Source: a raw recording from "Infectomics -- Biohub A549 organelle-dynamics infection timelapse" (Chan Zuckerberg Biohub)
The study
Live A549 human lung adenocarcinoma cells carrying a fluorescent reporter are imaged in 3D over time on Mantis, a label-free and light-sheet microscope, under three conditions: uninfected, Zika virus (MOI 5) and Dengue virus (MOI 5). The collection was made to follow organelle dynamics during infection.

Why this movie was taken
It is one of 12 uninfected control fields (wells B1 and B4), with no virus or vehicle added; fields of one well may overlap. Top panel: fluorescence, green = G3BP1, a cytosolic protein that gathers in stress granules. Magenta is the viral sensor channel, but this well shows only background there, so its cells appear to lack the sensor. Bottom panel: label-free phase of the same field, one plane. 22 frames, 27.8 min apart, from 5 h to 14.73 h after the other wells were infected (taking the archive's hours as the first frame). 0.190 µm per pixel. The record lists "2" for empty frames shown black; whether this is a count or a frame number is unclear. Fluorescence is a projection that may miss part of the cells' depth, shown at gamma 0.7 with fixed contrast; the brightest parts can saturate. Bleaching, drift and focus are not corrected.

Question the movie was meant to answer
Without virus, how are G3BP1 distribution and brightness, and cell shape, movement and number, over these hours, and does anything change?

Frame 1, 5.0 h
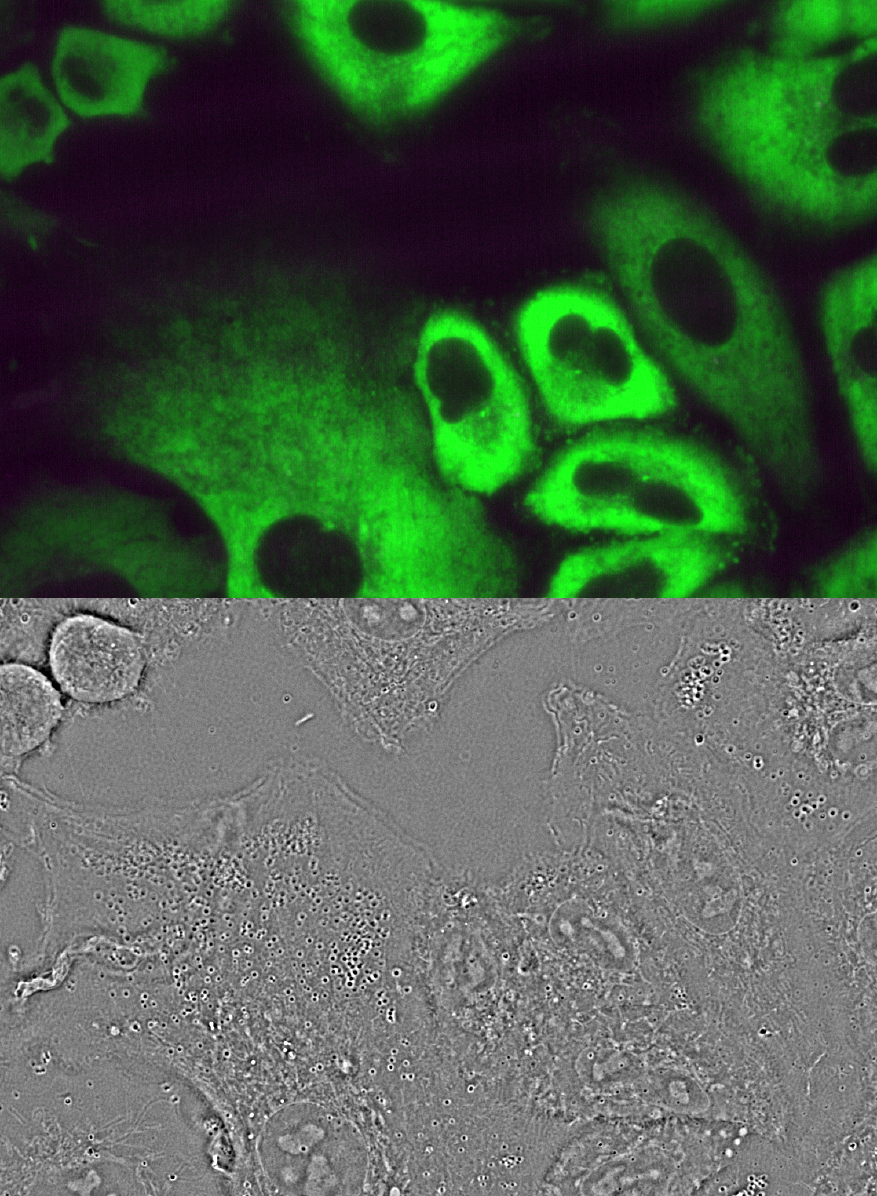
These are A549 lung epithelial cells growing as a loose sheet, each carrying tagged G3BP1, an RNA-binding protein that normally stays dispersed in the cytosol. When translation initiation stalls, released mRNAs give G3BP1 many binding sites and it condenses with them into stress granules. Flaviviruses are known from other work to interfere with this response, so these uninfected cells define how G3BP1, cell shape and movement behave without virus, and whether culture or imaging alone provokes stress.

At the start the cells look largely unstressed. G3BP1 fills the cytoplasm smoothly and is kept out of the nuclei, with none of the many large foci of a full stress-granule response. A few tiny puncta sit beside nuclei and along the margins of the brightest cells; their identity is uncertain. Brightness differs greatly between neighbours, probably from unequal reporter expression and cell thickness.

Several bright, compact cells have lobed or paired nuclei, while a very large neighbour is spread thin. In phase, nucleoli are distinct and many cells contain refractile droplets, probably lipid droplets or vesicles. Thin margins border cell-free ground, leaving room to migrate. Two adjacent cells are rounded, perhaps recent daughters or poorly attached cells; one frame cannot decide.

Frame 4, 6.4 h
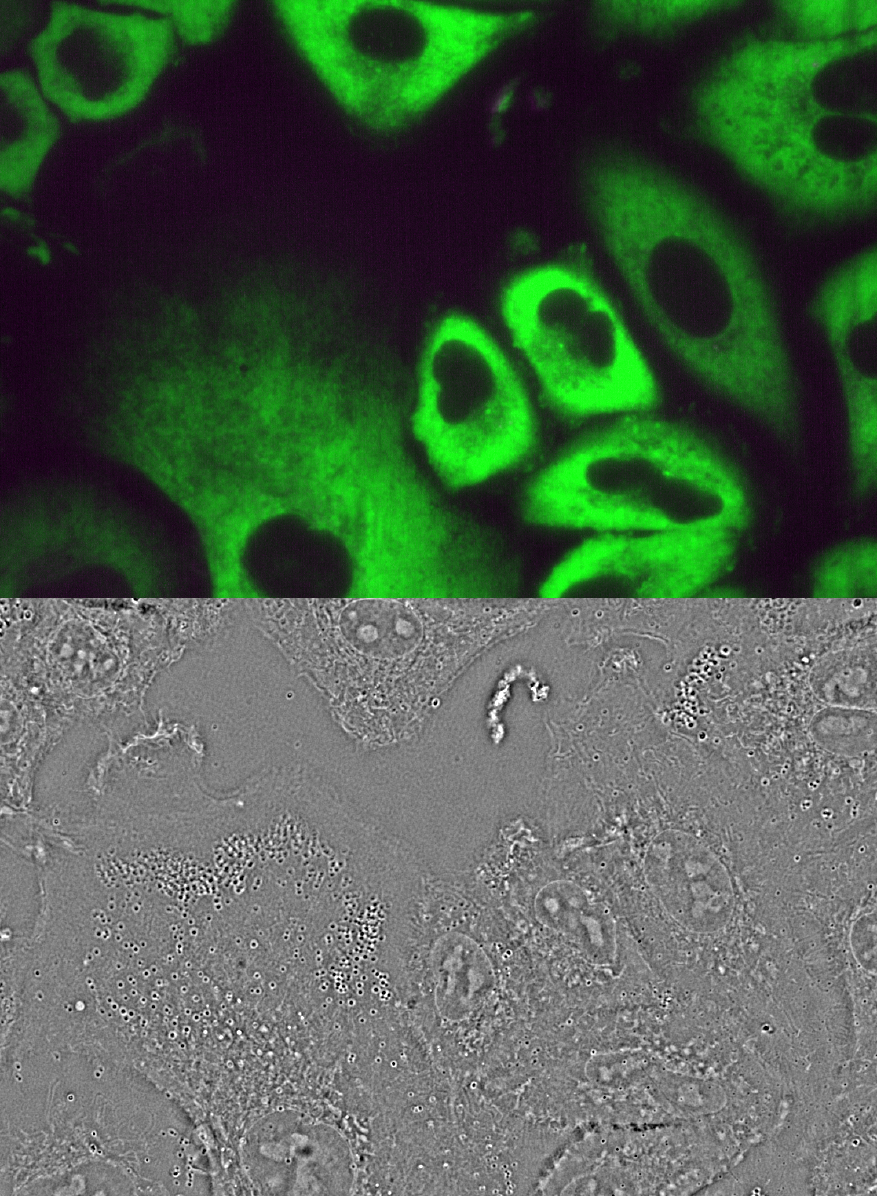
The rounded pair has settled back onto the substrate. By 5.9 h both cells are flat and broad, with well-defined nuclei and nucleoli, and they remain so at 6.4 h. Such rapid spreading favours two daughters rebuilding adhesions after mitosis over dying or poorly attached cells, although the division itself was not filmed. G3BP1 filled their cytoplasm and was excluded from their nuclei even in the first frame, so nuclear envelopes had probably already re-formed.

Elsewhere, cells remodel more than they travel. One compact bright cell shifts slightly toward the open ground and extends a small ruffling lobe containing dim G3BP1. In the huge spread cell, droplets gather into a dense arc behind the thin margin, probably through cytoskeletal transport or flow.

G3BP1 stays diffuse. The tiny perinuclear puncta persist without obvious growth, so stress granules are not visibly assembling. In the binucleate-looking cell at the upper right, small G3BP1-poor holes become clearer, probably vesicles or droplets displacing cytosol.

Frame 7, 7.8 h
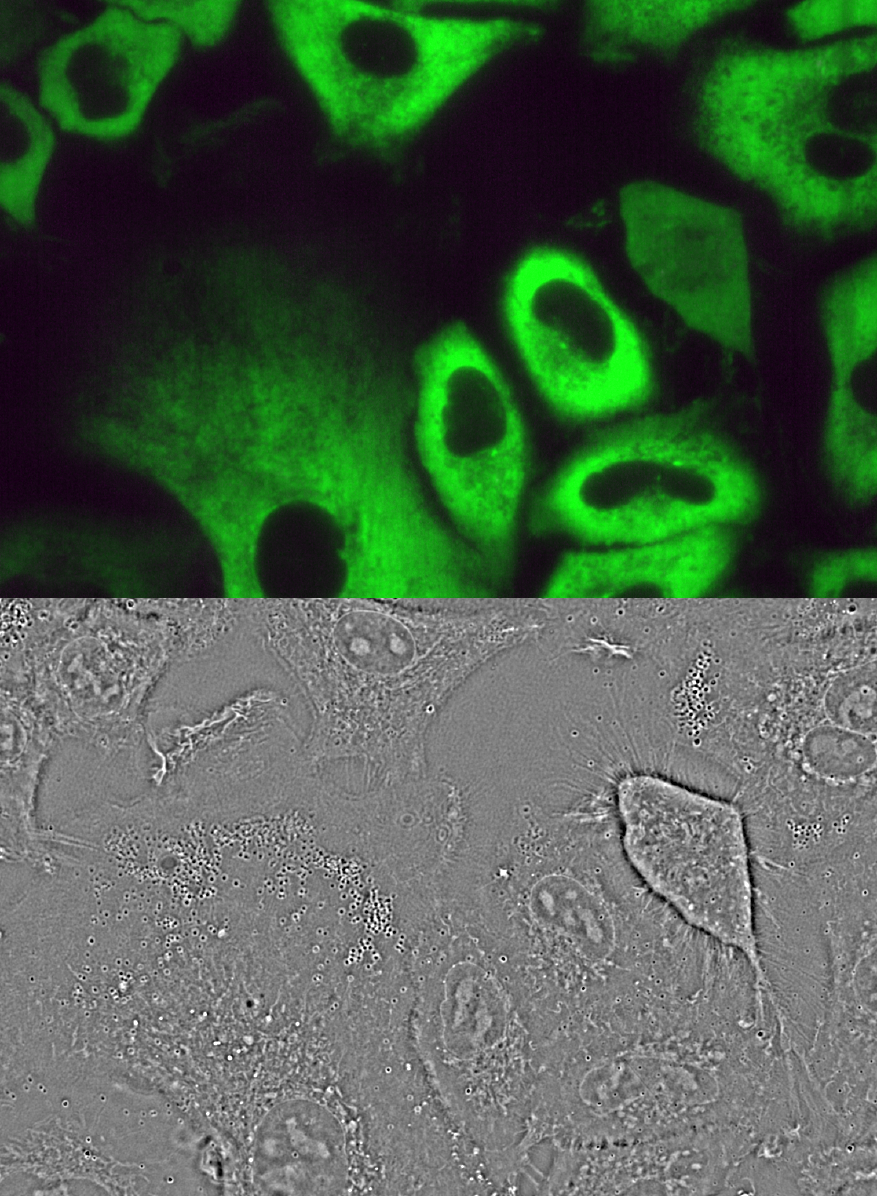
The dim, elongated cell beside the compact trio is probably entering mitosis. By 7.3 h its oval nucleus becomes almost circular at constant profile area, about 230 µm², so it rounds rather than swells, as a nucleus would when the tension of a spread cell relaxes. By 7.8 h the cell has pulled in its thin margins, leaving a fringe of retraction fibres, and G3BP1 is no longer excluded from a sharply bounded nucleus. G3BP1 now mixes through the whole body, with only a faint darker patch at its centre that may be condensed chromosomes. Nuclear-envelope breakdown best explains this, probably while Cdk1 activity dismantles adhesions and cortical tension rounds the cell. Detachment or early death remains possible, but there is no blebbing, and only separation into daughters would settle it.

Around the open ground, the huge cell's lamella advances until it meets the margin of the cell above, bridging the gap. One compact neighbour's lobed nucleus smooths to an oval, probably as forces on it shift. G3BP1 stays diffuse even in the rounding cell, and the few perinuclear puncta show no sustained growth, so no stress-granule response is visible.

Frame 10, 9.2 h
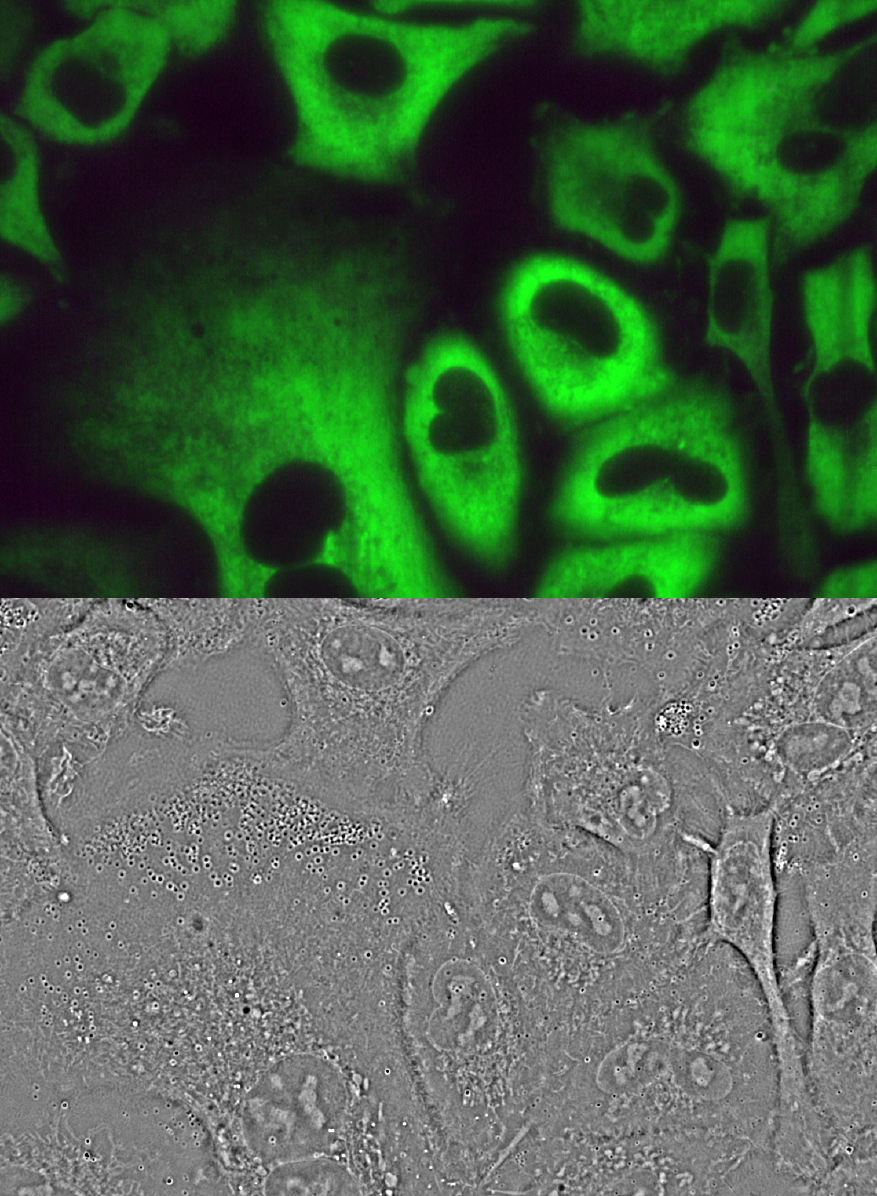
The rounded cell completes division, confirming the mitosis suspected at 7.8 h. By 8.2 h it has become two small daughters, each with an irregular G3BP1-poor centre that is probably still-compact chromatin. Surface blebs, strongest on the daughter facing the open ground, fit the cortical contractility of mitotic exit rather than death, because both daughters then flatten. By 8.7 h G3BP1 is excluded from bounded nuclei, so the envelopes have re-formed as effective barriers within about half an hour.

The daughters re-attach differently. One spreads a broad, ruffled margin into free space and its nucleus becomes kidney-shaped; the other stretches along the mother's remaining tail, which probably guided it, and stays narrow.

The compact neighbour's nucleus indents again, so its earlier smoothing was temporary. The huge cell's nucleus advances and a second nuclear profile emerges behind it, suggesting it is binucleate. G3BP1 forms no stress granules in the dividing cell or its neighbours.

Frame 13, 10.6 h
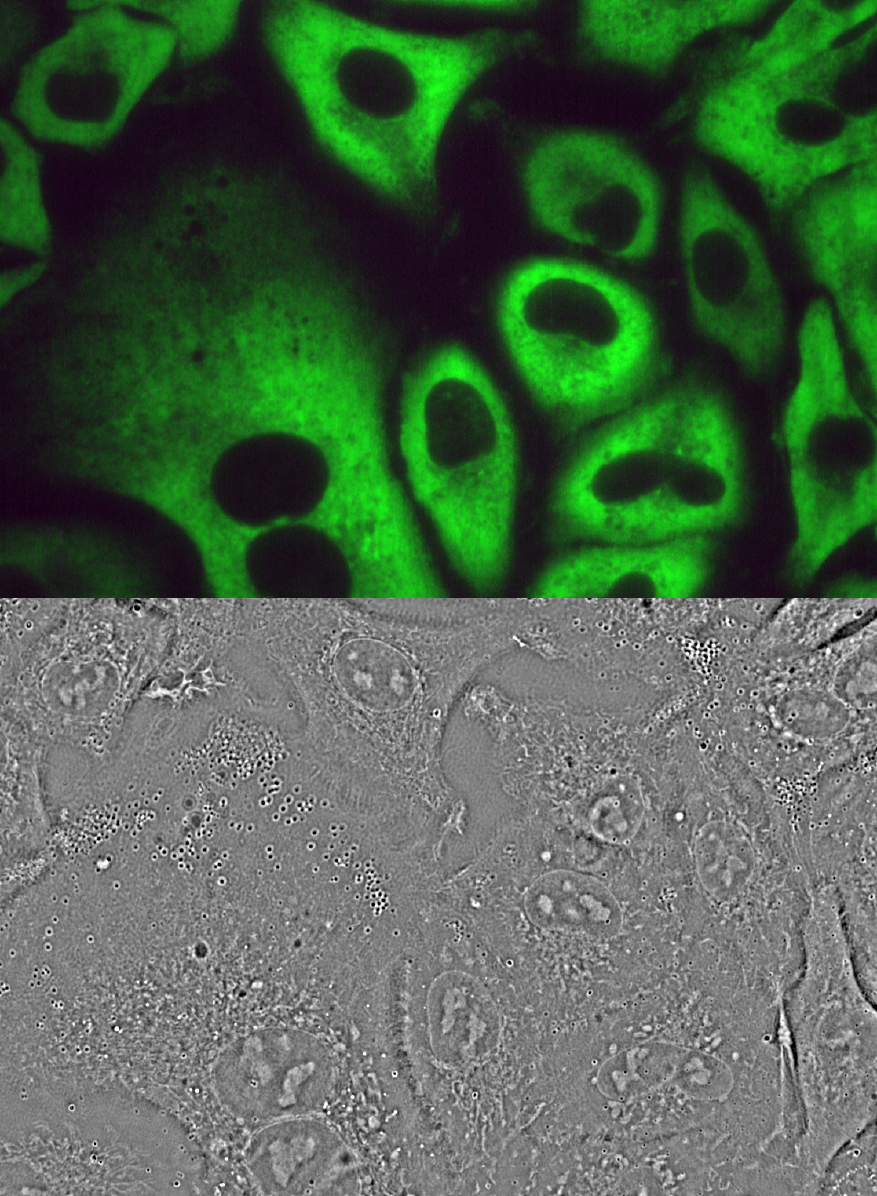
The second daughter finishes re-adhering after mitosis. Through 9.6 h it is still thick and anchored by the mother's tail, but by 10.1 h its body flattens and its nucleus widens. By 10.6 h the tail contains almost no visible G3BP1 and the cell is a broad leaf shape, so the tail was probably a temporary anchor, drawn in as new adhesions formed. A thin refractile strand still lies along its track, perhaps its last remnant. The first daughter keeps an indented nucleus, so spreading does not always smooth nuclei.

The neighbour beside that strand narrows to a spindle. It may be retracting to migrate or preparing to divide; its nucleus still excludes G3BP1.

In the huge cell, the second nucleus comes mostly into view within shared cytoplasm, though the border still cuts it, strengthening the binucleate reading. Its droplet arc breaks into clusters, showing that this organization is reversible. From 10.1 h several small, round G3BP1-free bodies appear among the droplets near its margin, probably endosomes or small vacuoles. The compact neighbour's nucleus rounds out again.

G3BP1 remains diffuse, and the punctum above the bilobed nucleus persists without growing: division and spreading trigger no visible stress granules.

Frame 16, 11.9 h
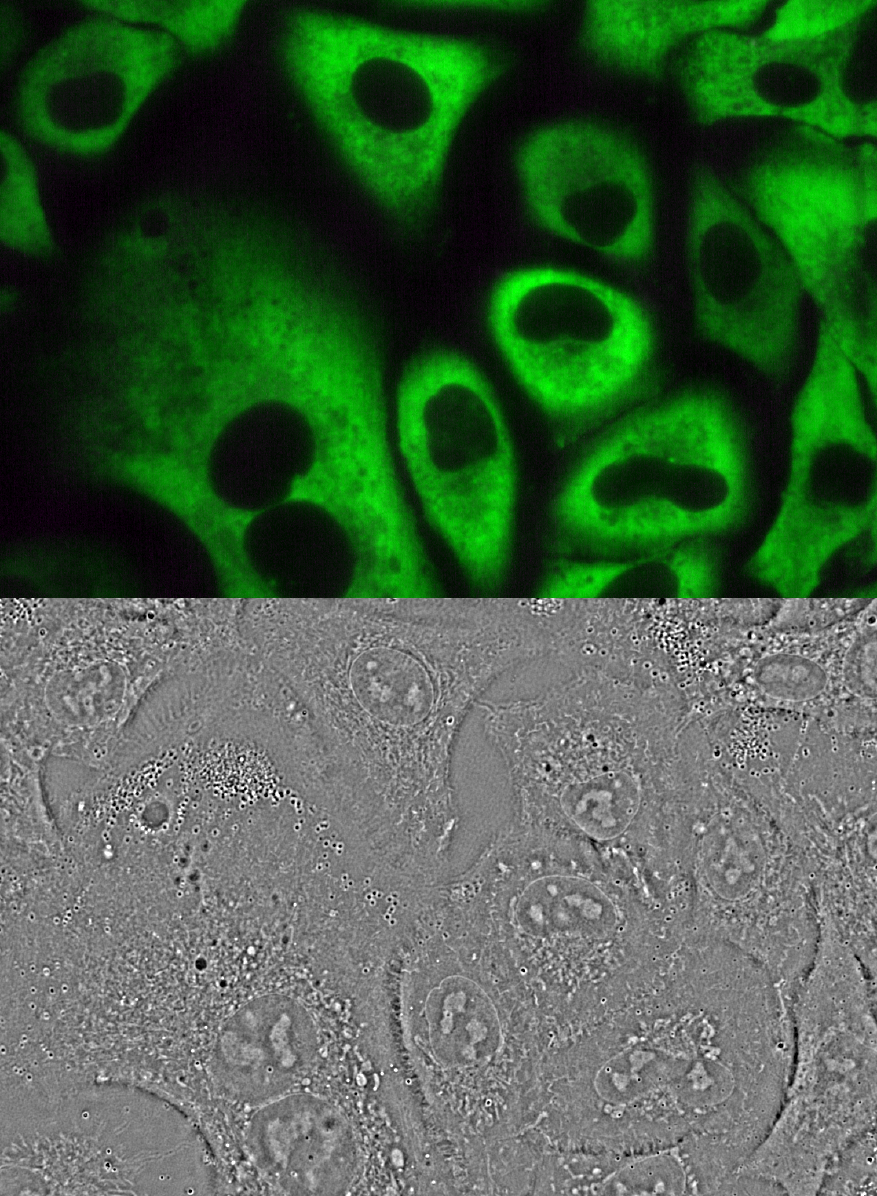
The spindle-shaped neighbour re-spreads instead of dividing, so its earlier narrowing was probably a temporary loss of adhesion or a migratory retraction. The refractile strand beside it thins between 11.0 and 11.5 h, its lower body broadens by 11.9 h, and G3BP1 stays excluded from its nucleus. A dark rim still marks its contact, so that side remains steep. The leaf-shaped daughter also widens and becomes more angular as neighbours press close.

In the bilobed cell, the cleft shifts slightly but the bridge between the lobes stays about 6 to 7 µm wide. One continuous, lobed nucleus fits this better than two overlapping ones, which could slide apart.

The huge cell regroups its droplets into a continuous arc by 11.0 h, then packs them toward the advancing margin. Meanwhile the small G3BP1-free bodies leave the droplets and move inward, so traffic within one lamella runs in both directions. Between 11.5 and 11.9 h a round G3BP1-free compartment about 5 µm across appears among the droplets, probably a vacuole formed by macropinocytosis or vesicle fusion. The upper nucleus becomes notched beside the second.

G3BP1 remains diffuse; the punctum above the bilobed nucleus does not grow, so there is still no visible stress-granule response.

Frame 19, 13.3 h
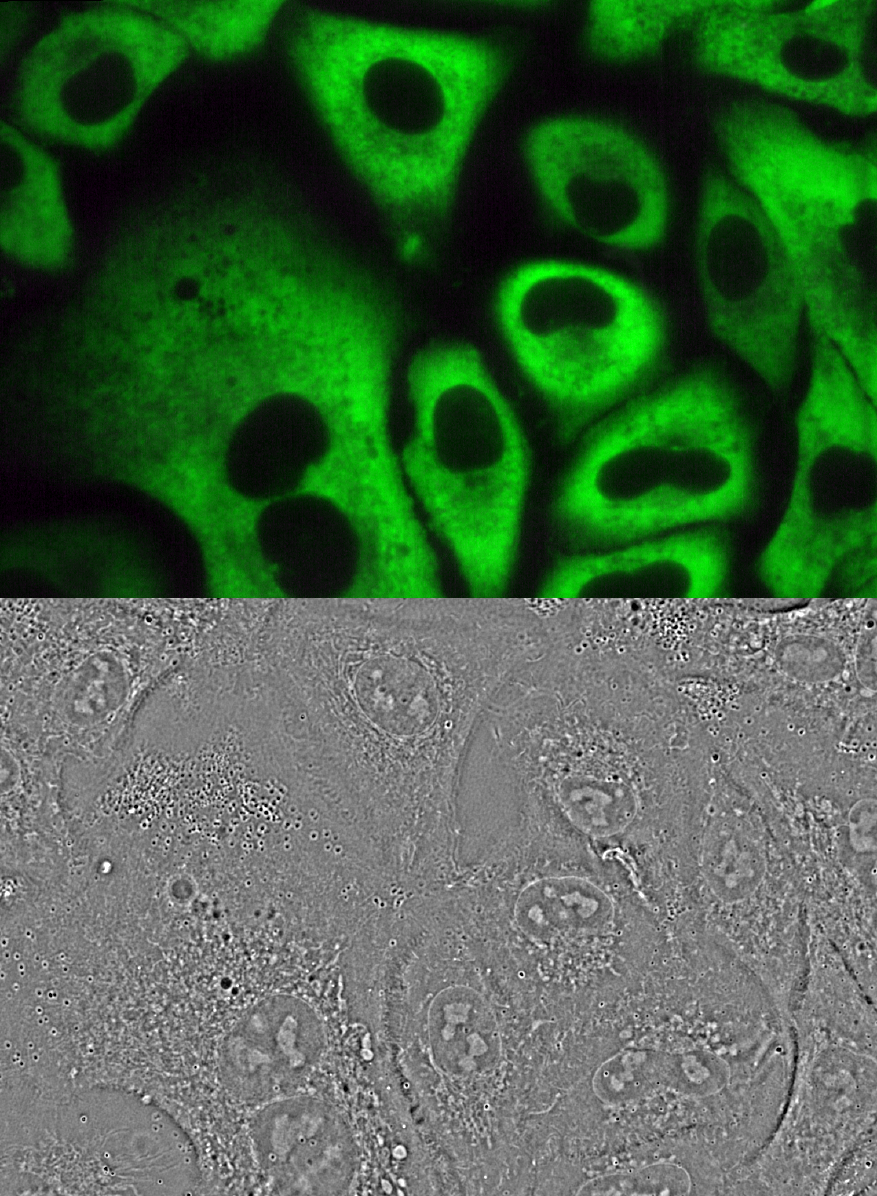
The sheet enters a quieter phase, with no division and most movement inside cells. In the huge cell, the vacuole that appeared by 11.9 h travels back from the margin toward the nuclei, about 14 µm by 13.3 h, while its diameter falls from about 5.0 to 4.3 µm. Macropinosomes are known to migrate inward and contract as they mature (PMC4179697), so this fits one, probably moved by dynein or rearward flow; a change in focal depth could exaggerate the shrinkage. It catches up with the small G3BP1-poor bodies that moved inward ahead of it, and by 13.3 h they lie beside it. The packed droplets behind the margin loosen.

The brightest compact cell's nucleus curves further around a G3BP1-poor patch rich in granular organelles, probably the centrosome and Golgi region. Its lower-left neighbour's nucleus smooths while its upper end becomes blunt. Refractile folds or fibres thicken beneath the notched daughter, suggesting membrane strained at that contact.

The triangular cell shows a bright G3BP1 patch at its tip only at 13.3 h, probably a thick ruffle. G3BP1 otherwise stays diffuse, without a stress-granule response.

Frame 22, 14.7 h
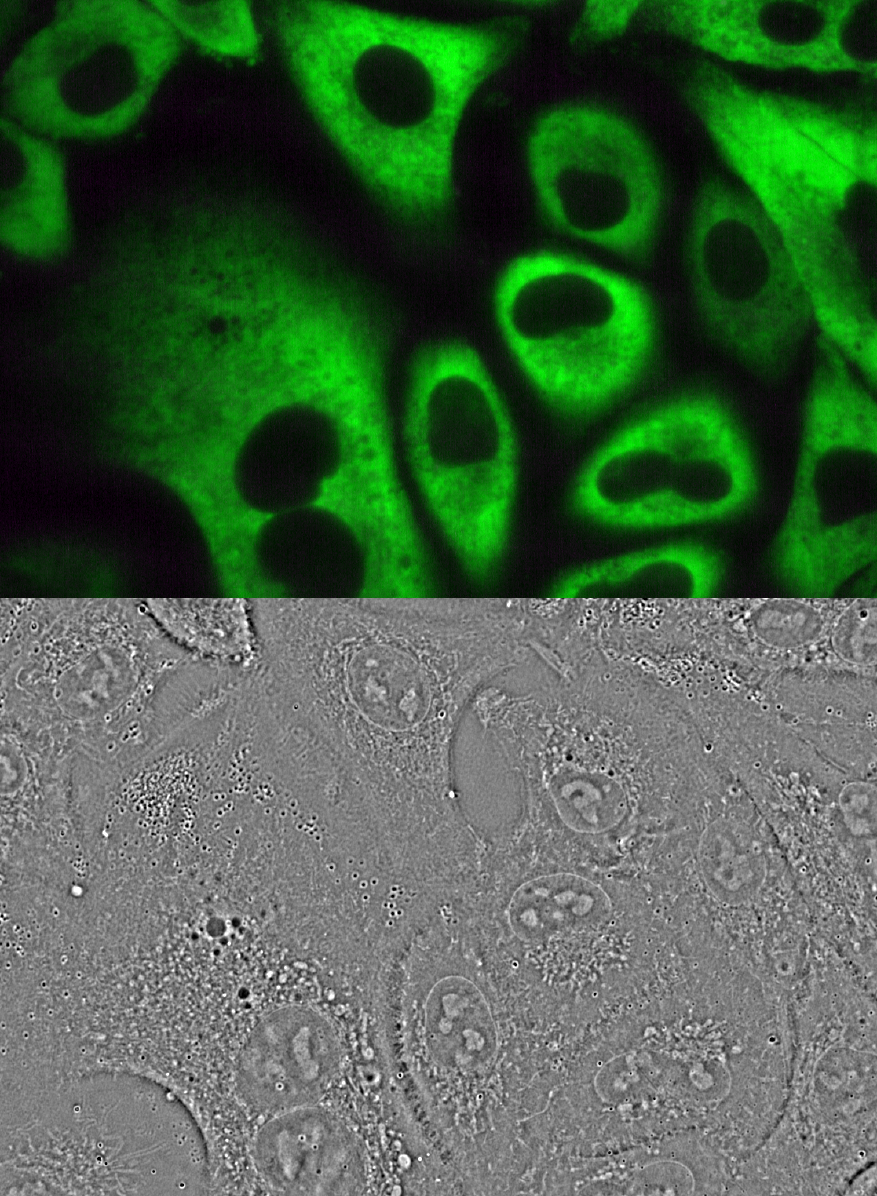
A second cell, at the upper-left border, very probably divides. By 13.8 h it has drawn in its lamella to a smooth, rounded body trailing retraction fibres, by 14.3 h its margin blebs, and by 14.7 h an angular cell spreads outward again with a G3BP1-poor region, probably a re-formed nucleus, just inside the frame. This repeats the order of the filmed mitosis at the same pace; the border hides the division itself and any sister, so it is not proven.

In the huge cell, the vacuole moves about 9 µm further toward the nuclei and shrinks to roughly 3.5 µm, settling among several smaller G3BP1-poor bodies. This strengthens the macropinosome-maturation reading, although fusion with its neighbours cannot be resolved. The droplets behind the margin scatter again, leaving a smaller cluster.

The notched daughter's refractile folds flatten by 14.3 h and are mostly gone by 14.7 h, suggesting relief of strain or excess membrane at that contact. The triangular cell's G3BP1-rich tip vanishes by 13.8 h, as expected of a transient ruffle.

The compact cells seem to draw apart in fluorescence, but phase still shows thin contacts, so sampled depth probably explains this. The punctum above the bilobed nucleus fades from 13.8 h, and G3BP1 stays diffuse.

